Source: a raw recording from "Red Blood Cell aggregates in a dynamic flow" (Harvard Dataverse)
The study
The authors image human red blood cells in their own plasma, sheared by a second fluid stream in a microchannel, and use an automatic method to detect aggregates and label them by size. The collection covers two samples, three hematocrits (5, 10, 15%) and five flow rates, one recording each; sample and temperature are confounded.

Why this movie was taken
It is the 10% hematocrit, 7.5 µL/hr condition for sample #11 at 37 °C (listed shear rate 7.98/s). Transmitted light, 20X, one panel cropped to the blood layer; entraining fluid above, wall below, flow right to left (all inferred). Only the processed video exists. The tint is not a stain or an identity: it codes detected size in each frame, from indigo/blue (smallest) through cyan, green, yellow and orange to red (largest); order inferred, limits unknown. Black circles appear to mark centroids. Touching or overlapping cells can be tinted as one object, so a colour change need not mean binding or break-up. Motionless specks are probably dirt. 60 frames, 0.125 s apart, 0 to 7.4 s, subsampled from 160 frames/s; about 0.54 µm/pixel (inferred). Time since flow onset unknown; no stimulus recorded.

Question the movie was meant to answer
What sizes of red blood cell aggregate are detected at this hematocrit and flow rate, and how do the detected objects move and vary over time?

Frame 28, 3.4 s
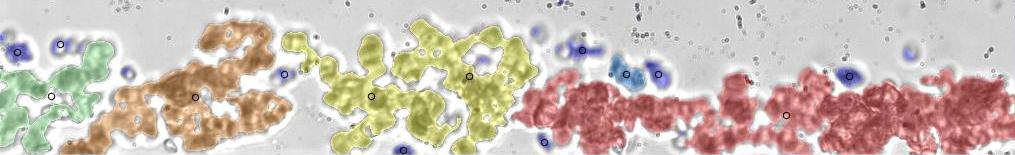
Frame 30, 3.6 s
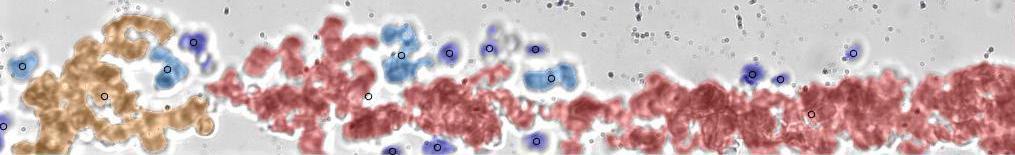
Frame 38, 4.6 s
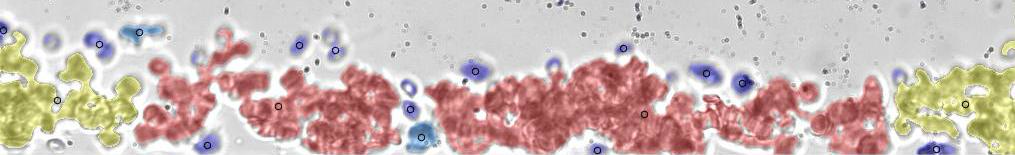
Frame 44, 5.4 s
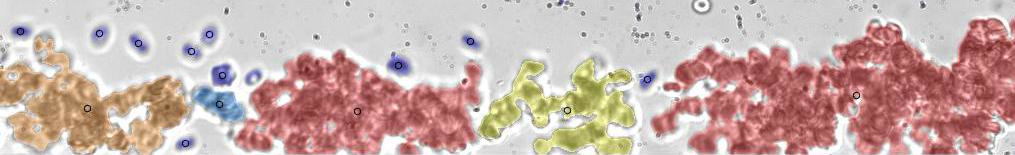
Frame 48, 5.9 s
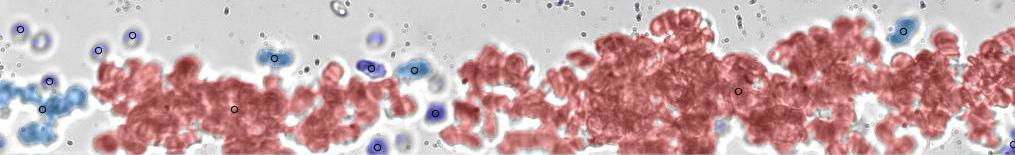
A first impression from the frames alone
The red cell layer thins by about 40%, then thickens again, and the thick phase coincides with the late slowing. Seen: cells reach almost the top of the crop at 0-2.6 s. A low, flat-topped dense body then arrives and fills only about the lower half at roughly 3.3-4.4 s. From about 5.4 s the layer again reaches near the top. By eye from the contact sheets, thickness goes from about 70 to 40 and back to 70 µm. The fastest dense bodies (about 36-40 µm per step) belong to the thin stretch, and the slowest motion comes with the thick one. The notes treat velocity and aggregate size but not layer thickness. Inference: if the ratio of the two streams drifts, layer height, shear rate, local cell number and projected overlap all change together, so one nominal shear rate does not describe the recording. The thin region travels in with the cells, so part of it may be a thickness wave made upstream. A thicker, more viscous aggregated layer could also slow the fluid near it, which competes with a simple pump decline.

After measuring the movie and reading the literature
Thin blood stretch drifts past; slowing probably separate
In this recording the red blood cell layer becomes about a quarter thinner and then recovers; the thin stretch is carried in with the flow, and since two slower-or-faster sister recordings pair slow flow with a thin layer instead, the match between thick layer and slow flow looks like coincidence, though this movie alone cannot prove it.

What could not be tested comes first. There is no pump record, no view of the junction and one recording per condition, so the cause is inferred. In this movie the speed data are also too noisy to say whether the slowing happened everywhere at once.

Blood at 10% hematocrit runs along one wall and is dragged by faster saline. The reader saw the layer thin by about 40%, recover, and be thickest when slowest. The thinning is real: 57 µm early, 42 µm in frames 28-40, 59 µm at the end, in all 12 threshold and size settings. That is 26%; extreme frames give 36%.

The thin region arrives rather than forming everywhere. A tilted pattern explains 83% of the height map against 39% for a simultaneous one, and tilting wins in 3 of 3 slow recordings. The thinning front moves close to cell speed in 2 of 4 fronts. The recovery front does not: it outruns the cells, so growth or later lumps contribute.

Speed is clearly near-simultaneous in one recording of three, 5 µL/hr. In the main movie the near-wall slowing is uneven: strong in the middle and right, little on the left.

Does thickness cause slowness? The pairing is found in 1 of 3 recordings; the other two are slow when thin. Within single frames, near-wall speed does not depend on local height (slope 0.03, -0.49 to 0.61), but a control built from real frames shows that only effects near -2 µm/s per µm or stronger would be noticed; the late change would need about -5. A modest local effect, or a thick plug slowing the whole channel, is not excluded.

The reader's proposed test needs correcting. A change in stream ratio starts at the junction and is carried downstream, so convection does not rule it out; only total flow changes everywhere at once.

Could processing make this? Projection through a channel about 60 µm deep merges cells at different depths, so the envelope is a cell outline, not the fluid interface, and coverage underestimates cell loss or re-packing. The tinted, cropped video limits the envelope to detected cells, but no clipping was found and thresholds do not matter. Sampling 60 of about 1200 frames makes speeds approximate, and a field-wide median blurs a front that takes some 20 frames to cross. Seven seconds catches one cycle, so any coincidence of height and speed may be chance.

The nearest paper, PMC6053157, already says local hematocrit varied, averaged it out and assumed steady flow. Moving interfaces under varying pump flow are known, as are syringe-pump pulses. What remains is a caution for three slow recordings: one layer thickness does not describe seven seconds.

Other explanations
- Thick, viscous layer slows the fluid locally (about 12%). Within frames of the main movie, near-wall speed v local height: slope 0.03 µm/s per µm (-0.49 to 0.61). The control on real frame pairs is weak: an injected -1 came back as -0.59 (-1.24 to 0.13), not separable from zero; an injected -2 gave -1.17 (-1.84 to -0.42) and is detected. So only effects of about -2 or stronger are excluded in this movie; the late change (near-wall 100 to 50 µm/s for 50 to 60 µm) would need about -5. In Q5 an injected -1 is detected (-1.11, -1.36 to -0.73) and the real slope is -0.21 (-0.43 to 0.05), so a small effect remains possible. This replaces the earlier, over-clean synthetic control. Mid-height falls in speed with thickness over time (r -0.52, -0.59) go with this rival.
- A thick plug raising resistance and slowing the whole channel (about 10%): not tested by within-frame comparison; Q5 and Q10, slow when thin, count against it as a rule.
- One flow change driving both height and speed (about 10%): height tilts, and its sign against speed differs between movies.
- Detection, crop or projection alone (about 3%): see full report.

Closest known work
Nearest: PMC6053157 (opened, parts): apparently the same device and sample; reports local hematocrit variation in words and averages it out. Left as new: only the measured height drift in 3 recordings, front speeds, and the inconsistent height-speed sign.
- PMC7142492 (opened, passages): blood-saline co-flow with a deliberately pulsed blood pump; blood-filled width tracked; imposed, with periods of 120-480 s.
- PMC7231304 (opened, passages): syringe pumps give pressure pulses at low flow rates; no blood.
- PMC5937607 (abstract only): simulated temporary local hematocrit rise behind slow infected cells; different mechanism.
- PMC4545193 (tried, not in the open collection): the authors' method paper.

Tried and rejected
Plain full-band correlation jumped between false peaks; replaced by time-smoothed path tracking, whose main-movie correlations at mid-height are still only 0.16-0.18. A first tilt test of speed mistakenly used correlation strength instead of displacement; its speed and injection lines are discarded and rerun in a check (its height and front lines are unaffected). The synthetic injection of a check (-1 recovered as -0.71, r -0.82) was too clean and is superseded. Left-right lag of near-wall speed in main, 15 frames with r 0.59, went against simultaneity; slow clumps passing may explain it but this was not tested. In Q10 the local slope in the 13-27 µm band is positive (0.88, 0.06 to 1.85), opposite to viscous slowing. Scale: a 487 µm field would mean about 0.48 µm/px if it matches this width; percentages unaffected.

